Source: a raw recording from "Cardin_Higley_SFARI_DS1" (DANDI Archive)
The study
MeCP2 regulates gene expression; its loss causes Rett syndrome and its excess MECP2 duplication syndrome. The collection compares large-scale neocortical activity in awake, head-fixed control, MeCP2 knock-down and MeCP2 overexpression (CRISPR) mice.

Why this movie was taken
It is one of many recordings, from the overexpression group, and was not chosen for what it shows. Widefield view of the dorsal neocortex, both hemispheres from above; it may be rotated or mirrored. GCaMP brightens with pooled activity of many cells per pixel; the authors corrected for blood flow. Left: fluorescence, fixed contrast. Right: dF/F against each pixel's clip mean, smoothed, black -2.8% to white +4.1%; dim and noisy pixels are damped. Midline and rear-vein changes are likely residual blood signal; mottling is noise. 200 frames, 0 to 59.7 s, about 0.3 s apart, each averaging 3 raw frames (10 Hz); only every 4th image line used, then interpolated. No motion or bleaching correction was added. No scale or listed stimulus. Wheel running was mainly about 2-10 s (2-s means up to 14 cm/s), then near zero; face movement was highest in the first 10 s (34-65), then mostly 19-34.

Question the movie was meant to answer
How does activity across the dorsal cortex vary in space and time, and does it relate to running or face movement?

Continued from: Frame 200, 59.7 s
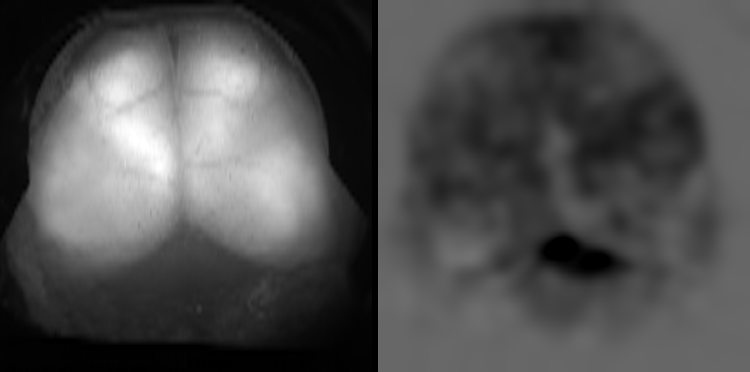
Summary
The dorsal cortex of this awake mouse moves repeatedly between widespread low and raised states, and GCaMP reports each as pooled activity of many neurons. Thalamic, callosal and arousal inputs are known to synchronize the hemispheres and probably do so here, though none was measured. In other mice, coupling through the callosum is strongest in quiet wakefulness (PMC8253780).

Cortex starts low (0.0 s), recovers by 1.2 s, then sinks at 3.0-4.5 s, mostly before fast running. The strongest surge comes at 5.1 s (about 3%) and collapses by 6.0 s, frontal areas first; a second running-period surge peaks at 9.3 s (2.3%). After running, activity settles lower (10.2-17.7 s) but keeps fluctuating. Posterior areas rise on both sides at 13.8 and 19.2 s, and a deep low follows at 24.3-24.9 s. Broad rises return at 21.9, 31.5, 42.3-44.1 and 49.5 s. Shorter cycles fill the last seconds, ending in a low at 59.7 s that is milder in posterior cortex. Residual blood signal probably exaggerates several changes, especially near the midline and rear vein; the brain shows no measurable sideways shift. Tissue behind the cortex rises and falls with it, so scattered light or a correction residue may add to the shared swings.

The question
The movie answers this partly. It shows clearly that activity varies within a second, usually across both hemispheres (mirror areas correlate at about 0.9), with regional differences: posterior rises at 13.8, 19.2 and 57.9 s, and lateral frontal rises at 46.5 and 54.3 s.

Running goes with higher activity but is not required. Cortex averages about 0.9% above its mean over 4-10 s and slightly below it afterwards, and 2-s wheel speed correlates moderately with cortical signal (r about 0.4). Yet broad rises at 21.9, 31.5 and 49.5 s come with the wheel still, and that at 42.3-44.1 s with only slight wheel movement. One main bout cannot separate running from time. Facial movement relates weakly overall (r about 0.3), but the two largest rises after running fall in the two 2-s periods with most face movement after the first 10 s (42-44 and 48-50 s), while a lateral frontal rise at 54.3 s does not. A frame-by-frame face trace is needed. One animal cannot show a MeCP2 effect.

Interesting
1. Posterior cortex, probably visual and association areas, rises before central cortex in two events (13.8-14.4 and 57.9-58.5 s). This could be corticocortical spread or staggered thalamic input. Confidence is low, because central cortex was strongest at 42.3 s, lateral frontal cortex led at 46.2-46.5 and 53.7-54.3 s, and there is no consistent posterior lead over the minute. Onset lags across many events at full frame rate, with areas registered to an atlas, would test it.

2. The running-period surge faded front first (5.4-6.0 s), whereas the 49.5 s surge faded posterior first (49.8-50.4 s). Different inputs or inhibition may end activity in different states. Confidence is low, with one example each. Many running and resting surges, recorded with face video and pupil size, could be compared, then inhibitory neurons manipulated.

3. The rear vein mostly rises and falls with cortex, without a lag (r about 0.6), yet sometimes reverses within 0.3 s while cortex stays raised (42.6 and 50.1 s; also dark at 31.5 s). No consistent delayed venous response appears, and sideways brain movement is too small to explain the reversals; imperfect blood correction over a large vessel is likelier. Confidence is moderate that the signals differ, low about cause. Reflectance imaging and calcium-insensitive fluorescence controls would separate blood signal from vertical movement.

